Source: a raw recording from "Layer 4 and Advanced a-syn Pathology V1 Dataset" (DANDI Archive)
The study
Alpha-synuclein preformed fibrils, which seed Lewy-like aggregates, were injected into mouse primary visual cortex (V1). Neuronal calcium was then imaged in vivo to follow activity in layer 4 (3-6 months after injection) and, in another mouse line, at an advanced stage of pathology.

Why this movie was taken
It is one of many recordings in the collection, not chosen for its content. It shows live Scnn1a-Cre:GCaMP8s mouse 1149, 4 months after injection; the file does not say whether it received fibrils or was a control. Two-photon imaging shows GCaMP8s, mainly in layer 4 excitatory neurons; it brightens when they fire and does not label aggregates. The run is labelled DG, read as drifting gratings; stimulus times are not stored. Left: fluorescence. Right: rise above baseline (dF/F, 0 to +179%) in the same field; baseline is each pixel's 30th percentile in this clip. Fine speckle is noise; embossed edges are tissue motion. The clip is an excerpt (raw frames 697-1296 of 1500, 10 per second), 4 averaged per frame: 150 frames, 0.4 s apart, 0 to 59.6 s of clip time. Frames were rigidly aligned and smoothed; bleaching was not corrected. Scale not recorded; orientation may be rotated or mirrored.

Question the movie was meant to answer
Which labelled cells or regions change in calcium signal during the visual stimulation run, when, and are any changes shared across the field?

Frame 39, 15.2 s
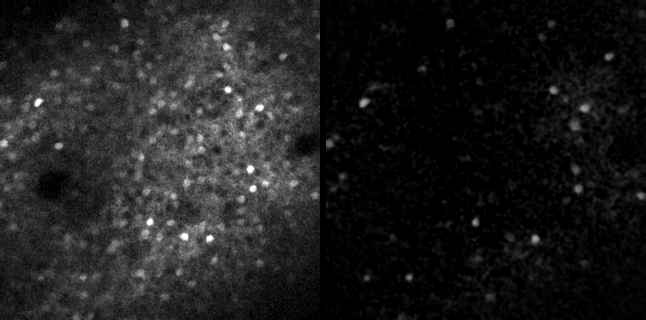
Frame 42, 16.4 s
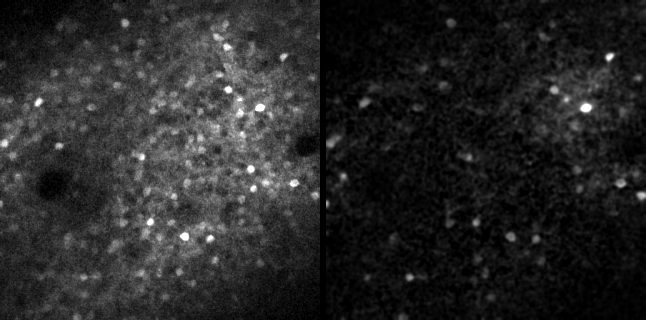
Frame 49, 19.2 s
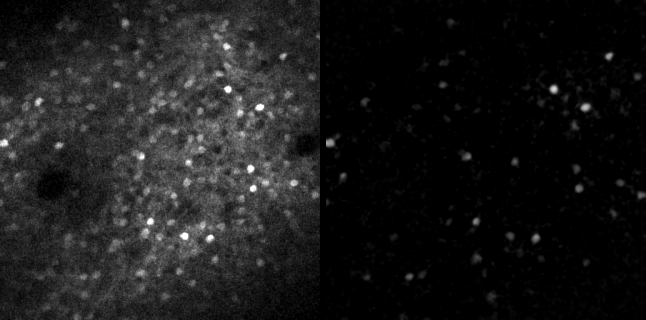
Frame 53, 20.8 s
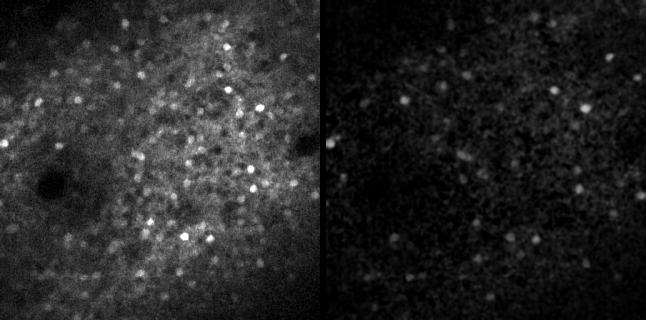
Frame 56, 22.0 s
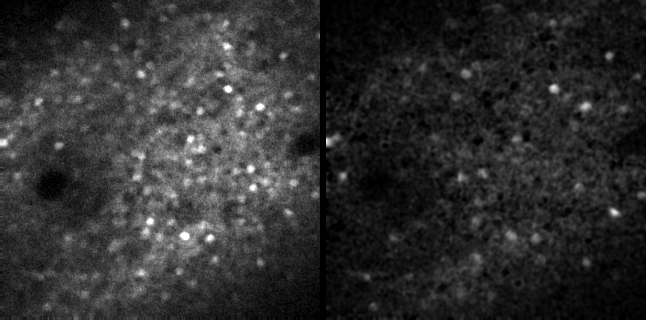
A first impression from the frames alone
An early-active set of neurons goes quiet for about half a minute, then returns almost together at the end. The frames show that the lower soma below the smaller vessel (active at 13.6-20.8 s), the edge neuron bright at 16.8 s and the mid-field neuron bright at 23.2-25.2 s are quiet or weak during the 33-46 s episode, when a different set fires. At 56.0-57.6 s somata at the same positions light up again. The pair member is then brighter than in any earlier sampled frame. Because the same somata return in focus, drift of the imaging plane becomes a weaker explanation for the turnover. Recurring ensembles are known in V1. I infer either a repeated grating or internal reactivation of an ensemble, and stimulus times are needed to separate them.

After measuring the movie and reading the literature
Some early-active visual neurons return; the set doesn't
In a mouse's visual cortex, three nerve cells picked by eye were active early, went mostly quiet for about half a minute and fired again, but only 6 of 41 early-active cells did so, about what chance gives, although early-active cells do tend to fire together in a second recording of the same mouse.

What cannot be tested comes first: stimulus times, running and injection identity are missing, so cause is open. The claim that the early set returns came out against: 6 of 41 early cells are active at the end, with 6.3 expected.

Layer 4 neurons prefer particular gratings, so different cells should take turns during a grating run. The reader noticed three cells active early, quiet for half a minute, then active again. All three do return. The lower soma near the vessel and the edge neuron are silent at 33-46 s and peak at 57.6 s. The mid-field neuron fires in the gap, at 45.6 s, and its early activity starts as the others fade. Return onsets spread over about 3 s.

Extending this to a set fails by count, but the measures disagree. Early-end similarity is above shifted traces (0.126 against a null mean of -0.345), and a wider early window gives 15 cells against 10.6 expected (p=0.055). Against that, the correlation is not different from zero across cells, becomes negative once middle activity is accounted for, and 19 of 30 end-active cells were on in neither earlier window. I keep only that some early cells return.

What holds up is coactivity. Early and middle cells oppose each other more than shifted traces would. Another run of the same mouse covers about half this field. There, 12 of 13 early and 13 of 14 middle cells sort with their own group, and pair correlations carry over (r=0.55, 38 cells), also at large distances, without a global event, and more weakly without slow changes (0.32). Two of the reader's three cells belong together there; the mid-field neuron does not.

Could optics or processing do this? Static structure shifts slightly with the blocks, which leaves a small chance of drift. Dark cell shadows keep their depth, and most active cells rise faster than they fall. So drift is weak, although three returning cells alone do not show it. Averaging cannot make returns 30 s apart. The clip baseline exaggerates exclusivity, and the excerpt forces late returns to cluster near its end.

The likeliest cause is shared grating preference or behavioural state, an inference. The 6-7 s onset rhythm fits trials, but the spontaneous movie has a rhythm too (4.1 s). Internal reactivation remains possible.

This covers one mouse and two recordings. Recurring ensembles in mouse visual cortex are known (nearest: PMC8376248, a check, layer 2/3); only a layer 4 example in a fibril study is added. No source paper was found.

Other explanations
1) Chance return of sparse active cells, three picked by eye: about 60% for the narrow claim 'the set returns'. For: 6 of 41 against 6.3; partial correlation -0.22. Against: early-end similarity exceeds shifted traces; 15 against 10.6 with the wider window; two of the three cells are coactive in the second recording.
2) Internal reactivation of an ensemble, 10-15%. For: groups persist across recordings. Against: no match to a spontaneous run; most end cells were not early cells. Needs stimulus times.
3) Drift of the imaging plane, about 5%. For: static image correlation falls from 0.987 within early to 0.964 early-middle, and its block pattern follows activity (r=0.78). Slow drift could also repeat between recordings. Against: early-end is no better (0.966); 248 dark shadows keep depth (-0.255, -0.252, -0.258); a different recording gives 0.689; 85% of active cells rise faster than they fall; pair structure survives removal of slow changes.
4) Neuropil or behavioural state, about 10%. Mean neuropil regression leaves the groups intact, but running and arousal were not recorded.
5) Synuclein pathology: untestable, as injection identity is absent.

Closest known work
Nearest: PMC8376248 (opened in passages), Long-term stability of cortical ensembles. Same: coactive groups in mouse visual cortex recur across sessions, spontaneous and grating-evoked; more than half of ensembles stable. Differs: layer 2/3, one grating orientation with known times, no fibrils. Left as new: only one example in mainly layer 4 cells of one mouse in a fibril study.
PMC11015011 (opened in passages): activated and inactivated neurons form orientation-tuned ensembles in awake mouse visual cortex. Same: opposing groups. Differs: stimuli known.
PMC8643497 (opened in passages): cortical imaging after striatal fibril seeding; correlations raised during whisking only. Differs: somatosensory cortex, no returning set.
PMC4338011 (opened in passages): V1 correlations awake and anaesthetised. Differs: no slow block turnover.
PMC6971207 (not opened, search opening only): layer 4 V1 excitatory neurons imaged longitudinally.

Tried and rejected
Shifted-trace null for return: passed but not taken as proof. Its expected value is strongly negative because one long event per cell cannot fill both windows, and it does not ask whether early cells are favoured over other cells; counts say they are not.
'End cells avoid middle cells': 5 against 11.1 expected (p=0.009), but Spearman -0.37 is not significant against shifted traces (p=0.068), so this is weakened.
'New end cells belong to the early group in the second recording': only 3 cells, p=0.098; rejected.
A stimulus cycle of about 53-56 s: similarity 0.21 at 56 s lag and 0.12-0.27 for the first 4 s with the end; too little overlap to test.
Spontaneous matching failed. The first match for upper soma and edge cell was wrong by 19.8 and 24.6 px and was redone by position. Wrong-offset controls had 7-11 cells and one reached p=0.012, so small samples are noisy.
Processing: 4-frame averaging to 0.4 s and smoothing can blur onsets but not create returns 30 s apart. The per-clip 30th-percentile baseline can make cells look more mutually exclusive; the shift null shares that baseline. The 60-s excerpt of a 150-s run puts any return after a long gap near the end, so clustering there is partly forced and longer recurrence is untested. Rigid alignment leaves local motion, which matters for the embossed global event, so that event was dropped as a control.

